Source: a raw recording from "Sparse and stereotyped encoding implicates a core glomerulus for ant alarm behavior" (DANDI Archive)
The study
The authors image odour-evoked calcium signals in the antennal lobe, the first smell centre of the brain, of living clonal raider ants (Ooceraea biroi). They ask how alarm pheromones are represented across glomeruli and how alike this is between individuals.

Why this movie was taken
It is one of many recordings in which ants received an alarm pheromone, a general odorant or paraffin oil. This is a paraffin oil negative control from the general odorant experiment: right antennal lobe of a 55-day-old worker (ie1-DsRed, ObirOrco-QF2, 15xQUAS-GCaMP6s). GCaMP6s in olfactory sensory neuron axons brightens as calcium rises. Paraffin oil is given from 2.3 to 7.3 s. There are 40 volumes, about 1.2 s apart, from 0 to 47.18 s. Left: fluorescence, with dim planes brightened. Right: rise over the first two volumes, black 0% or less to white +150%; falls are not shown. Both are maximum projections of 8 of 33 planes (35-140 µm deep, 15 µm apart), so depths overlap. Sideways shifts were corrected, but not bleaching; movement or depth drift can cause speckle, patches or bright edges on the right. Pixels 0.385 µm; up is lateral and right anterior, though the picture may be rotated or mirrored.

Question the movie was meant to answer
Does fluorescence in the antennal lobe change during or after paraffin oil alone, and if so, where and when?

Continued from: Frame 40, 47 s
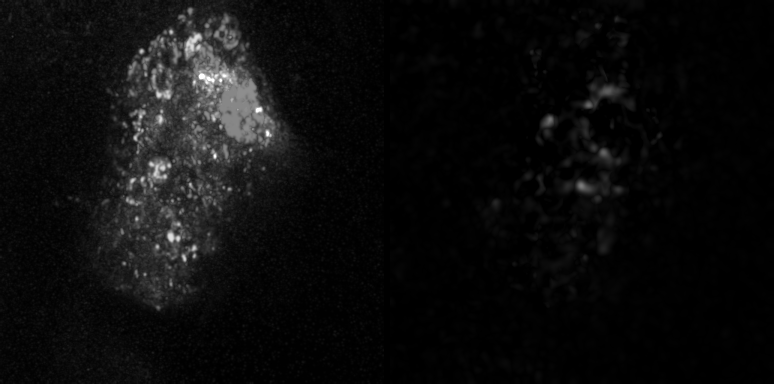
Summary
Olfactory sensory neurons carry odour signals from the antenna to glomeruli in the antennal lobe, where calcium entry drives transmitter release. GCaMP6s therefore reports input to the first smell centre. Here the axon terminals outlined the lobe at rest, including a bright rounded glomerulus, ring-like knots and a dense axon region.

During paraffin oil (2.3-7.3 s) the axons stayed close to rest from 4 s until delivery ended. The lobe probably shifted in depth repeatedly: at 2, 8, 12, 17-18, 24, 27, 30, 34, 38-39 and 44-45 s. In the larger shifts the rounded glomerulus filled out, edge rings broke up and rises traced rims and branches. Returns restored the earlier shapes and nearly cleared the map, as at 21, 31, 40 and 47 s. The excursions were of recurring kinds: the beaded chain beside the rounded glomerulus was already strongest at 2 s, and returned at 8, 12, 18, 30, 39 and 45 s, whereas 24 and 34 s repeated a smaller displacement.

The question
Fluorescence changes, but nothing shows that paraffin oil caused it. The movie answers partly: it argues against a strong, lasting or lobe-wide response, but cannot exclude a weak or brief one. The best evidence is the quiet delivery period from 4 s, the return at 10 s, and the still volumes at 15-16 and 21-22 s. In recordings of the same ant, responses to ethanol and isopropanol began at about 5-6 s, peaked near 8 s and stayed in one glomerulus for some 10 s; no glomerulus does that here.

Rises at 2 and 8 s fall near delivery onset and offset, and 8 s is when a real response would peak. However, they lasted one volume and reversed together with tissue shape, and similar changes recur long afterwards, at 12, 30, 39 and 45 s. The rounded glomerulus was no brighter at 8 s than in those later shifts. A different ant given only paraffin oil showed similar recurrent rises. The least certain place is the dense region, whose displayed brightness is clipped. Depth motion and a baseline of two volumes at different depths limit sensitivity; overall dimming was only about 3%.

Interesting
First, the lobe moves recurrently, with visible shifts about 2-7 s apart and no strict rhythm. Muscle, gut or haemolymph pumping could drive this. I am fairly confident of movement, but not of its cause. Faster imaging with a calcium-insensitive axon label, alongside video of the mouthparts and abdomen, would test it.

Second, a few terminals beside the rounded glomerulus brighten abruptly by about 75% at 46 s and remain raised at 47 s, although they were never raised before at similar depths. Another spot flickers from the start and peaks at 41 s. These could be spontaneous firing in a few axons; confidence is moderate for the first and low for the second. Longer, depth-corrected recordings before and after silencing antennal input would help.

Third, some glomeruli look ring-like, and the rounded one is a mottled disc. Sensory terminals may concentrate in an outer shell, as in honeybee glomeruli, whose cores lack them (PMC3807565). Confidence is moderate to low, since optical sections and overlapping depths can create rings. High-resolution fixed stacks labelling sensory axons, projection neurons and synapses would test this.

